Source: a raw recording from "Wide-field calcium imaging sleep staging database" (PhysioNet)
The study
A collection of GCaMP recordings from 12 mice, taken at 16.81 Hz and divided into 10 s epochs that the authors scored as wake, NREM sleep, REM sleep or artefact, as a database for sleep staging.

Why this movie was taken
It is one recording of many. This minute was picked from the file to hold a change of state if there was one, not for what it shows, and may be uneventful. It is live widefield imaging of the whole dorsal cortex; GCaMP reports calcium and single cells are not resolved. The authors scored the six 10 s epochs as REM, REM, REM, awake, awake, awake. No stimulus is stated. Single panel, front of the brain apparently up. Mid-grey is baseline, white +4.7%, black -4.7%; outside the brain is black. One contrast is used throughout, set for this movie alone. There are 504 frames from 0 to 60 s, each the mean of 2, enlarged 4-fold. Scale is not recorded. The whole-brain mean appears to have been removed, so shared slow waves are hidden and regions can look opposed.
Question the movie can be asked: does the spatial pattern or timing of cortical calcium signals differ between the epochs scored as REM sleep and as awake, and if so where and when?

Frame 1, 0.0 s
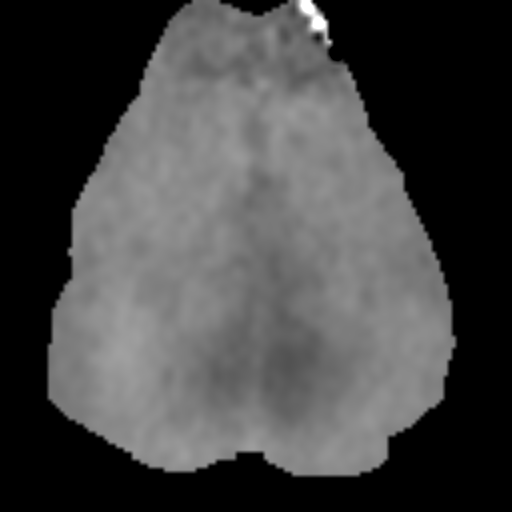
The dorsal cortex of a mouse is seen here as two hemispheres, with frontal and motor areas anteriorly, somatosensory cortex laterally, and retrosplenial and visual cortex toward the back. GCaMP brightens when calcium enters active neurons, so each patch reports the pooled activity of many cell bodies and processes, probably weighted to the upper layers. Thalamic input, long-range and callosal connections make these areas rise and fall together in networks, often mirrored across the midline. Brainstem and basal forebrain modulators set the regime: in REM sleep, other work shows high cholinergic tone with noradrenergic and serotonergic neurons nearly silent; on waking, these recover and sensory and motor traffic returns. The recording asks whether the cortical pattern changes as the animal passes from scored REM to scored wake, at about 30 s.

In this opening REM epoch, posterior medial cortex, probably retrosplenial and adjoining medial visual areas, sits about 1% below the brain-wide mean on both sides, more deeply in one hemisphere, while lateral and frontal cortex lie near or slightly above it. Because the mean was removed, this means relatively less calcium there, not necessarily silence. It is not the pattern expected from other mice, where retrosplenial and visual cortex were relatively most active in REM (PMC9653484). The olfactory bulb and its border are slightly low; the saturated spot on the bulb's edge is probably an artefact. One frame cannot show that this pattern belongs to REM.

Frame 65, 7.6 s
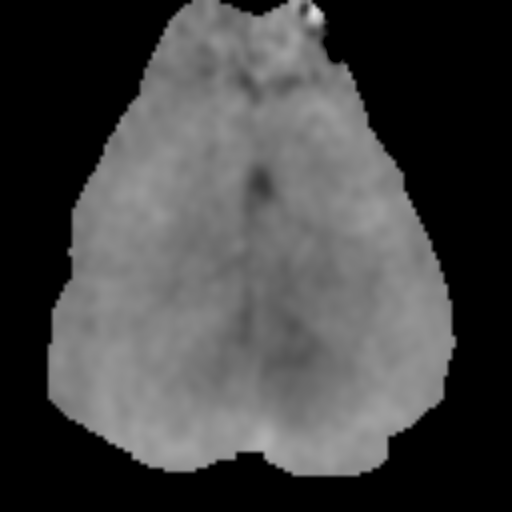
Retrosplenial and adjoining medial visual cortex stay below the brain-wide mean through this REM epoch, so the opening pattern is sustained for seconds rather than a single-frame fluctuation. Its depth varies: the low is strongest near 4 s, mainly in one hemisphere, then is shallower and more diffuse by 7.6 s, spreading forward into medial parietal cortex. Both hemispheres take part, as expected if callosal and shared thalamic inputs couple them, but unequally. Drive to this medial network may wax and wane relative to lateral sensory cortex; mean removal prevents saying which of them changed.

A small midline spot farther forward darkens, fades, then returns from about 5 s. Its fixed place over the fissure suggests the venous sinus, where blood absorption or movement could mimic lower calcium. A very dark one-sided patch lasts about a second, from 4.5 to 5.5 s, along the border between olfactory bulb and frontal cortex. The rostral rhinal vein runs along that border to the sagittal sinus (PMC4466257), so the patch is likewise doubtful as neural activity.

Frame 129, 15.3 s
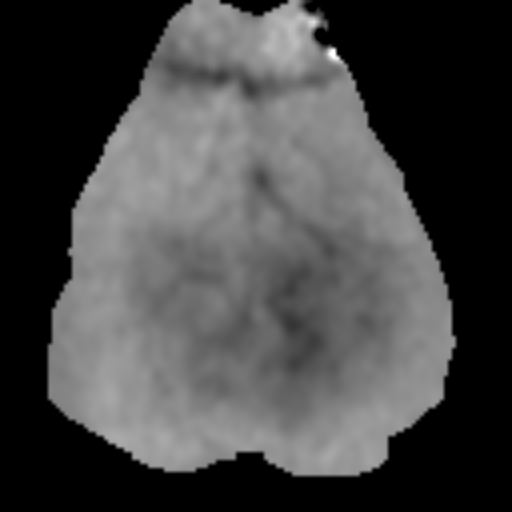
Two neighbouring regions sink separately within REM, so this pattern varies without a scored change of state. From 8.9 to 10.1 s a low occupies parietal and probably medial somatosensory cortex on both sides as well as retrosplenial cortex. The parietal part then fades and has nearly gone by 14.0 s, while retrosplenial cortex dips sharply on its own at about 13.1 s, to roughly 1.6% below the mean in the usually lower hemisphere. By 15.3 s the parietal low has returned. Visual cortex at the far posterior edge goes the other way, rising to about 1% above the mean by 12 s. Parietal and retrosplenial networks are thus not locked together here.

Both parietal lows also bring out thin branching lines, one running obliquely from the midline spot, that look like surface vessels. Blood volume may be rising there and absorbing GCaMP light; in other work cortical blood volume increased greatly in REM (PMC7758068). Lower neuronal calcium may contribute, and slight movement cannot be excluded. The transverse line along the olfactory bulb border fits a rostral rhinal vein (PMC4466257), but it is also strong near 14 s, so it does not simply follow the parietal low.

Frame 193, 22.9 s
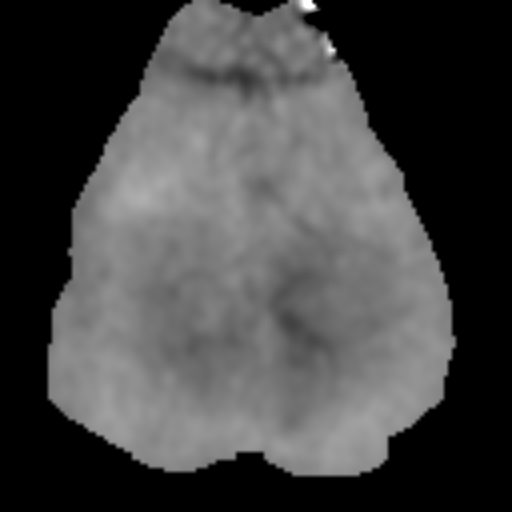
Retrosplenial cortex returns to about the brain-wide mean while parietal cortex stays low, so the REM low moves forward and outward. Both are still deep at 16.6 s. Parietal cortex eases by 17.8 s, deepens slightly at 19.1 s, eases again at 20.4 s and is moderate by 22.9 s, always deeper in the same hemisphere. Retrosplenial cortex recovers by 17.8 s, dips at 19.1 s, and reaches the mean or just above it on both sides by 21.6 s, dipping only mildly at 22.9 s. Lateral somatosensory cortex of the less affected hemisphere falls briefly at about 18 s. These swings within scored REM mean that a weaker low after 30 s would not by itself mark waking.

The oblique line from the midline spot stays visible at 17.8 s although the surrounding low has faded. That fixed course supports a surface vessel, but its contrast is only loosely tied to these quicker swings, so blood volume alone may not explain them; falling neuronal calcium remains possible.

The one-sided patch on the bulb border recurs from 16.6 to 20.4 s, nearly vanishes at 21.6 s, then returns as a fainter transverse line. Its sharp confinement where the rostral rhinal vein meets the sagittal sinus suggests changing venous blood or movement rather than cortical firing.

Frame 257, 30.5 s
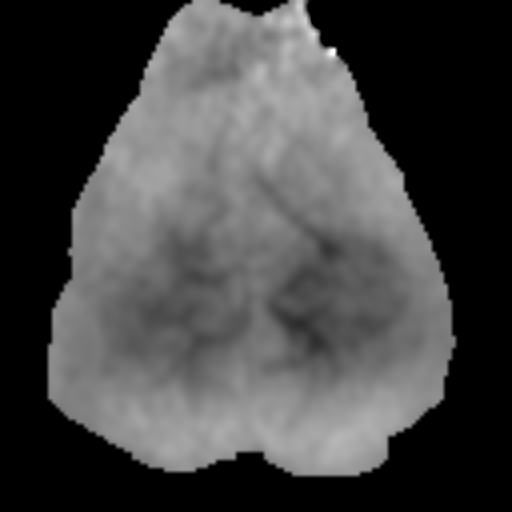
Parietal and adjoining, probably hindlimb and trunk, somatosensory cortex sinks into its deepest two-sided low as REM scoring gives way to wake. The low is faint and diffuse at 24.2 s, then deepens from about 26.7 s, first in the hemisphere that has usually been lower, then clearly in both by 29.2 to 30.5 s, to 1.5 to 1.9% below the mean. Retrosplenial cortex between the two lows stays near the mean, and far posterior visual cortex is about 1% above it, so this is no longer the medial pattern of the opening seconds. Anterolateral sensorimotor cortex is also raised throughout, brightest in the less affected hemisphere. Because all this begins before 30 s, it cannot be credited to waking, though 10 s scoring leaves the true transition time uncertain.

What looks newer, from about 29.8 s, is in front: the dark bulb border fades, while the frontal pole and bulb become relatively brighter and mottled. Just before, the border's darkest part shifts from one limb of the probable rostral rhinal vein to the midline and then toward the other limb, which suits venous blood better than firing. Branching vessel-like lines also sharpen posteriorly. Arousal could change vascular tone or move the brain, and either could contribute; frontal activation is possible, but one frame does not establish it.

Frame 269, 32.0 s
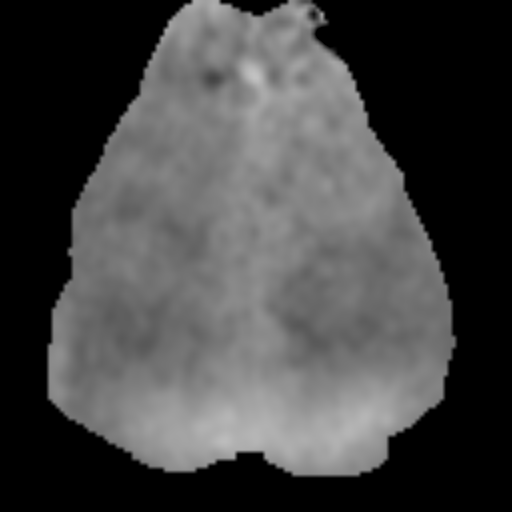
Parietal cortex loses most of its low within about a second of the scored onset of wake, while lateral cortex of one hemisphere falls. Parietal areas are still deeply low on both sides at 31.0 s, halve in the less affected hemisphere by 31.5 s, and are only mildly low on both sides by 32.0 s, when the usual hemisphere still holds the clearer patch. Over the same second or two, lateral and anterolateral sensorimotor cortex of the less affected hemisphere drops from near or above the mean to 0.4 to 0.9% below it, ending the anterolateral rise of late REM. That is the earliest cortical change close to the scored boundary. Altered sensorimotor drive, absorbing blood, or both could produce it. Similar parietal fades occurred within REM, so waking is not shown to be the cause. Retrosplenial cortex climbs above the mean and far posterior visual cortex stays high.

The oblique vessel-like line weakens and recovers within a few tenths of a second before nearly going by 31.7 s. Slow blood-volume change does not easily explain such quick reversals; pulsation or slight brain movement fits better. The bulb border's shifting spots also suggest movement rather than frontal firing.

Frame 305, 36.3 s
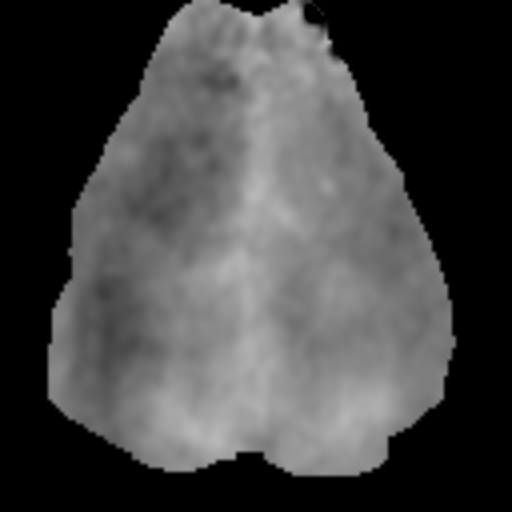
Cortex leaves its parietal low for a differently placed pattern, about 5 s into scored wake. Parietal areas first sink again on both sides from 33.4 to 34.8 s, so the fade at 32.0 s was only a pause; retrosplenial cortex dips with them but stays just above the mean. By 35.5 s the other hemisphere becomes the lower one, with its low in lateral somatosensory and probable motor cortex. By 36.3 s parietal cortex on both sides has reached the mean and retrosplenial cortex is about 1% above it.

This is the clearest departure so far from the sampled REM frames. Waking sensorimotor traffic could shift the balance between networks, perhaps with one-sided movement, but callosal coupling usually favours mirrored patterns. A low filling much of one hemisphere could equally be blood volume or brain tilt. A continuous bright strip along the midline sinus at 35.5 to 36.3 s shows that vascular contrast is changing at the same time.

The midline spot and oblique vessel return only briefly, around 32.4 to 32.8 s; the probable rostral rhinal vein darkens at its midline junction by 34.1 s, then fades, again suggesting vascular or movement effects.

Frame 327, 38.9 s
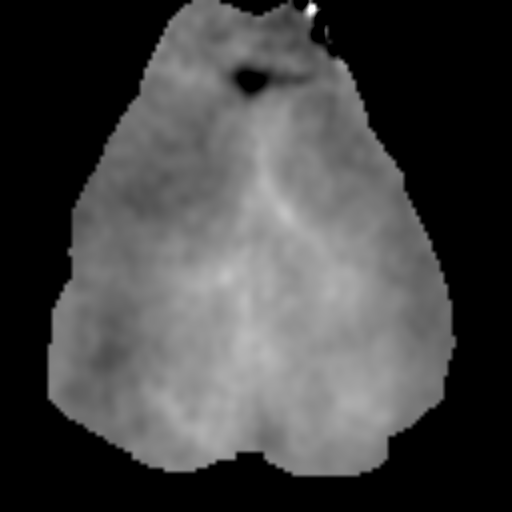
Retrosplenial cortex stays about 1% above the brain-wide mean on both sides for this whole stretch of scored wake. Parietal cortex slips slightly below the mean at about 37.1 s, then climbs steadily to about 1% above it by 38.9 s, so the reversal takes hold only over these two seconds. The one-sided low changes place rather than simply ending: its posterior lateral part is strongest near 36.7 s and halves by 37.6 s, but motor and anterolateral sensorimotor cortex of the same hemisphere remain 0.9 to 1.2% below the mean at 38.9 s, with the opposite motor cortex near the mean. One-sided frontal quieting, if neural, therefore persists.

An oblique line leaving the midline brightens from about 37.6 s and is sharp by 38.9 s, on the same course as the earlier dark vessel. Less absorbing blood there would raise the signal, and in other work arterioles constrict within a few seconds of waking from REM (PMC7758068). Part of the parietal rise may thus be vascular; neuronal calcium may add to it, though the unchanged position gives little support to sideways movement.

The probable rostral rhinal vein darkens abruptly at 37.6 s, lightens at 38.4 s and darkens along its other limb by 38.9 s, out of step with the slower parietal change.

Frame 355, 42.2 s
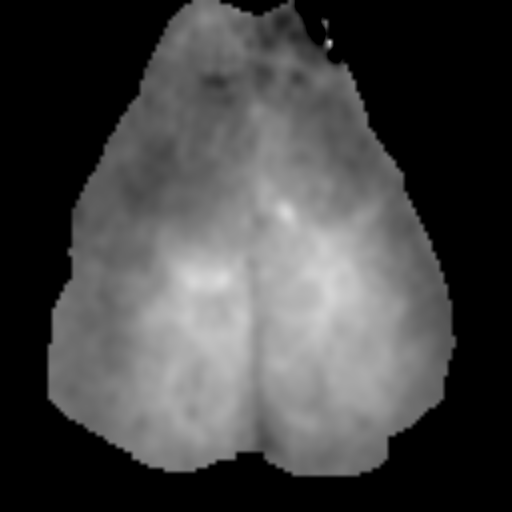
Parietal cortex rises further above the brain-wide mean on both sides, and retrosplenial and medial visual cortex remain high, extending the reversed pattern about six seconds through scored wake. Parietal areas climb by 40.0 s, level off at 41.2 to 41.6 s, then reach their highest so far, about 2%, at 42.2 s. Visual cortex at the far posterior edge does the opposite: after staying high since early REM, it falls to the mean or below by 40 to 41 s. Probable motor and frontal cortex sinks on both sides at 42.2 s, but remains clearly deeper in the hemisphere that has been low since 35.5 s. Posterior cortex is thus fairly mirrored, as callosal and shared thalamic coupling would favour, while frontal cortex is not. Mean removal means frontal or far posterior quieting and parietal activation could each contribute.

The oblique bright line looks shorter from 39.5 s mainly because surrounding cortex rises, so a vascular share remains likely. The midline over the sinus now stands out as a relatively dark strip, placing the broad rise in cortex beside it. Neuronal calcium or falling capillary blood volume could look similar.

The rostral vein line largely clears at 40.0 s, returns by 41.2 s, then breaks up, still out of step.

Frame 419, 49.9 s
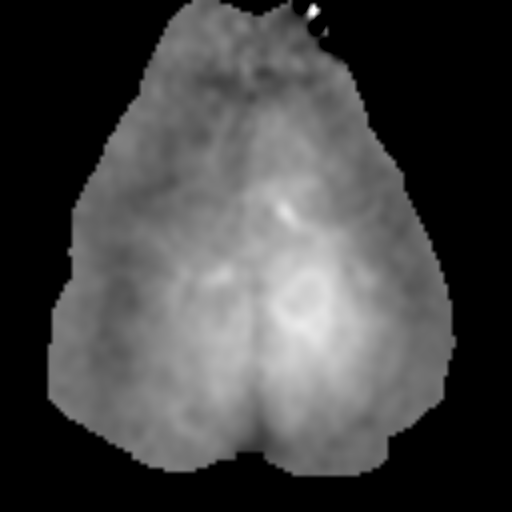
Parietal cortex reaches its two-sided peak at about 42.7 s, roughly 2 to 2.5% above the brain-wide mean, then becomes lopsided nearly 20 s into scored wake. The hemisphere carrying the oblique line keeps a strong rise that concentrates in parietal cortex by 46.0 s and extends forward beside the midline, while opposite parietal cortex falls below 1% by 47.4 s. Retrosplenial cortex stays above the mean on both sides. Far posterior visual cortex falls to about 1% below the mean at 46.6 to 47.4 s, then partly recovers. Lateral somatosensory cortex on the weaker side dips at 44.7 s, nearly recovers at 47.4 s, then dips again. Motor cortex of the stronger hemisphere recovers from its brief low at 42.2 s, while the other side stays low for most of the interval.

The oblique line is long at 44.7 to 46.0 s, and a short streak persists in opposite parietal cortex as its surroundings fade. Lower blood volume could contribute alongside neuronal calcium, and the fixed parietal ring could be vascular too.

The rostral vein junction is darkest at 43.0 and 46.6 s, each time with the posterior midline, which suggests shared venous change or movement.

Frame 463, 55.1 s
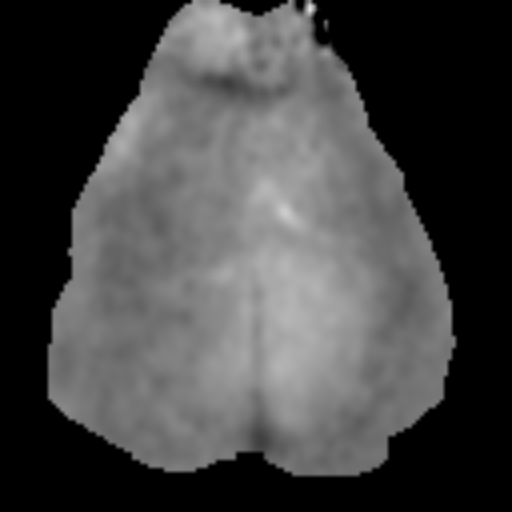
Parietal cortex keeps its lopsided rise until about 53.3 s, then relaxes by more than half within two seconds while the animal is still scored awake. The stronger hemisphere is highest around 51.7 to 52.5 s, near 3%. By 55.1 s its parietal ring has nearly gone and about 1% remains there and in retrosplenial cortex, while opposite parietal cortex is back at the mean. The waking pattern therefore also waxes and wanes, but without returning to the REM-like low. The ring's lower edge lies where a dark vessel-like line ran in REM, so the ring probably outlines vessels even though it fades more than the oblique line does. Falling neuronal calcium in parietal cortex fits the broad relaxation, though capillary blood volume could refill separately from larger vessels.

Probable motor cortex in the weaker hemisphere dips at 51.7 to 52.5 s and recovers by 53.3 s, perhaps a brief shift in motor drive.

The rostral vein's dark focus jumps across the midline by 53.3 s, then spreads back, and the posterior sinus darkens alongside it at 54.3 s. This again suggests shared venous change or movement, so the bulb brightening at 55.1 s, clearer on one side, is doubtful as firing.

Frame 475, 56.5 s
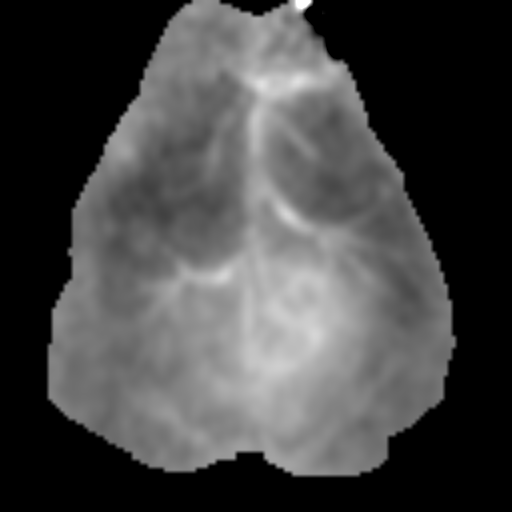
Motor and adjoining sensorimotor cortex falls well below the brain-wide mean on both sides late in scored wake, while retrosplenial and parietal cortex rises again in the usually stronger hemisphere, so the relaxation at 55.1 s was only a pause. The mirrored frontal low builds gradually from about 55.6 s, then deepens sharply between 56.1 and 56.5 s to 1.1 to 1.4% below the mean. Reduced motor network firing could contribute.

The vessels reverse too. The rostral vein and posterior sinus lose their dark contrast by 55.8 s, and the anterior midline and branching vessels brighten together until much of the vascular tree stands out at 56.5 s. Continuous bright vessels without dark partners fit poorly with simple sideways movement. Arousal-related constriction could reduce absorbing blood; alternatively, a brain-wide calcium fall would leave vessels, which contain no GCaMP, relatively high once the mean is removed. The parietal ring sharpens with the tree, which supports a vascular share in it.

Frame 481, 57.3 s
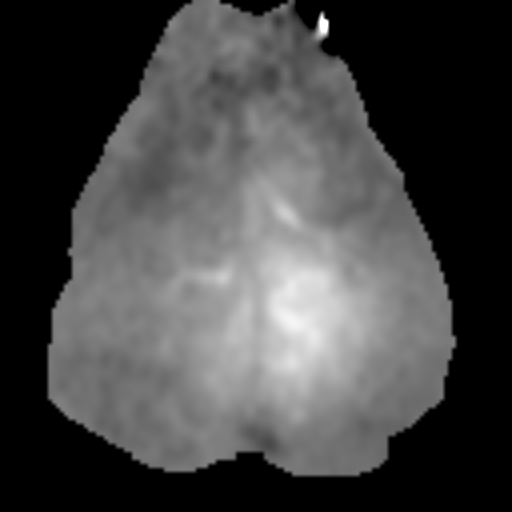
Motor and sensorimotor cortex recovers toward the brain-wide mean within about half a second, but unequally. The low is deepest at about 56.7 s; motor cortex of the stronger parietal hemisphere is back at the mean by 57.3 s, while the other side still lies about 0.8% below it. The anterior midline and branching vessels fade over the same moments, and the rostral vein turns from bright to patchily dark by 57.3 s, as the posterior sinus darkens too. Such a quick, joint reversal would fit a brief brain-wide calcium dip, with GCaMP-free vessels standing out only by contrast, although mean removal hides any such dip; vessel constriction would usually relax more slowly. Movement could still contribute.

Parietal cortex in the stronger hemisphere instead keeps rising and peaks at about 57.1 to 57.3 s, while retrosplenial cortex eases. The broad parietal rise strengthens as the vessel tree disappears, so it does not simply share that tree's cause, and local neuronal calcium gains some support. The ring's edges remain on lines that were dark in REM and probably still mark vessels. The oblique line and opposite parietal streak weaken with the tree but persist, probably reflecting a slower, separate blood-volume change.

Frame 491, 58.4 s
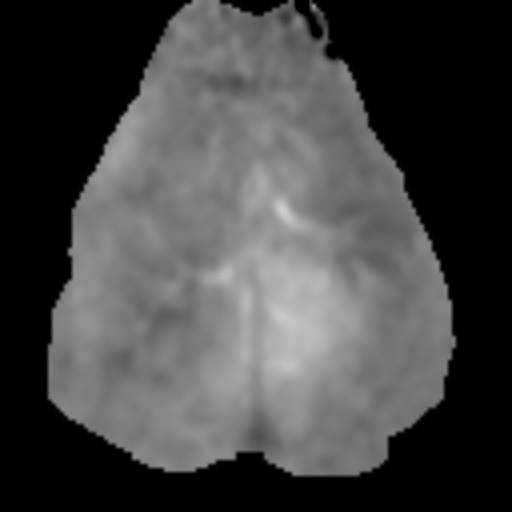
Parietal cortex in the usually stronger hemisphere relaxes over about half a second, mostly between 57.4 and 58.1 s, but stays moderately above the brain-wide mean at 58.4 s, with retrosplenial cortex still about 1% up. The medial rise of scored wake thus shrinks again without becoming the REM-like low. The parietal ring weakens with it but does not vanish, while the oblique line stays bright. Falling neuronal calcium could explain the quick part of the change, superimposed on a steadier vascular pattern. Opposite parietal cortex and lateral somatosensory cortex of the stronger hemisphere turn patchily lower by 58.4 s, and the remaining one-sided motor low has evened out.

The rostral vein darkens abruptly at 57.5 to 57.6 s, with the posterior sinus also dark, then largely clears by 58.4 s as fine frontal vessels faintly brighten. A rebound in brain-wide calcium could make GCaMP-free veins look dark, but the oblique line and opposite streak do not darken with them. Contrast alone therefore cannot explain all the vessel reversals; venous blood or movement probably contributes.

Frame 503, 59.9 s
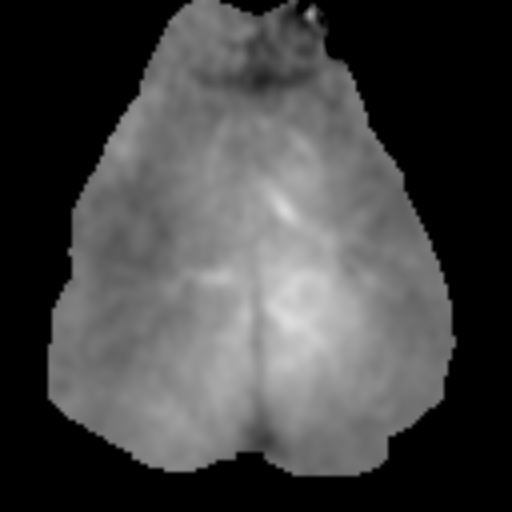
Parietal cortex in the usually stronger hemisphere climbs again from about 58.7 s, and its ring is clear by 59.4 to 59.9 s, so the fade at 58.4 s was another brief pause. Opposite retrosplenial and visual cortex rises more mildly, while lateral sensorimotor cortex of that weaker hemisphere sinks from about 58.9 s. This restores the medial-high, lateral-low arrangement of scored wake, through shifting neuronal drive between networks, a fall in blood volume, or both.

The rostral vein darkens from one limb to the midline by 58.9 s, nearly clears by 59.2 s, then darkens along both limbs by 59.9 s with the posterior sinus. Fine frontal vessels stay faintly bright meanwhile, again arguing against contrast alone.

Over the minute, parietal cortex passes from a deepening REM low to a fluctuating rise, but crosses the mean only 6 to 8 s after scored waking. Retrosplenial cortex was already back near the mean in late REM, and far posterior visual cortex went from high to slightly low. One transition cannot prove that state caused any of this.

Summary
Cortical neurons fire in networks tied together by thalamic and callosal connections, while brainstem and basal forebrain modulators set the regime and also influence vessel tone. GCaMP reports pooled calcium, but blood absorbs its light, so both can contribute here. During scored REM (0-30 s) two lows followed one another. Retrosplenial cortex was lowest in the first 17 s and then returned near the brain-wide mean. Parietal and adjoining somatosensory cortex sank repeatedly from about 9 s and was deepest on both sides at 29.2-31.0 s, while far posterior visual cortex stayed high. Just after 30 s, lateral and anterolateral sensorimotor cortex of one hemisphere fell, and it was strongly low by 35.5-36.7 s. Parietal cortex crossed the mean at 36-38 s, peaked on both sides at 42.7 s, then became lopsided, relaxing at 55.1 and 58.4 s without returning to the REM-like low. Far posterior visual cortex fell to or below the mean from about 40 s. Motor cortex dipped on both sides at 56.5-56.8 s as branching vessels stood out, and recovered within about half a second on one side, more slowly on the other.

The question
Partly. Within this minute the pattern differs. Parietal cortex averaged about -0.9% and -0.3% in the two hemispheres during REM and +2.2% and +0.8% over 40-60 s; far posterior visual cortex went from about +0.7% to -0.2%; motor cortex fell in one hemisphere only. Anterolateral sensorimotor cortex changed within about 2 s of the scored boundary, but the parietal and visual reversals came 6-10 s after it, so the first wake epoch contains both patterns. Both states fluctuated over seconds, so there is no clear difference in timing. The difference cannot be assigned to state: in two other REM-to-wake minutes from this mouse, parietal cortex changed the opposite way, from relatively high to low. In other mice, retrosplenial and visual cortex are most active in REM (PMC9653484), which the opening retrosplenial low does not match. Mean removal hides shared activity, and part of the change is probably haemodynamic.

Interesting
1. Surface vessels reverse contrast in place. The oblique line, opposite parietal streak and lower edge of the parietal ring are dark at 30.5 s and bright by 59.9 s, and the oblique line follows the slow parietal change closely. The ring is therefore at least partly vascular. In another minute from this mouse the same lines go from bright in REM to dark in wake, so a simple fall in blood volume on waking, though reported elsewhere (PMC7758068), is not a sufficient account; incomplete or excessive blood correction is possible. Confidence: high that vessels are involved, low for the direction of blood change. Test: simultaneous reflectance imaging, uncorrected fluorescence and a GFP control mouse.

2. Motor cortex dips bilaterally at 56.5-56.8 s while parietal cortex stays high. This could be a brief drop in motor network firing during a brain-wide calcium dip. Confidence: low to moderate. Test: restore the global mean and record EMG, whisking and motor units.

3. Sensorimotor cortex of one hemisphere falls soon after scored waking, and the parietal rise becomes one-sided on the other after about 43 s. Lateralised behaviour or uneven blood volume could explain both. Confidence: low. Test: repeat transitions with video of both body sides and haemodynamic correction.

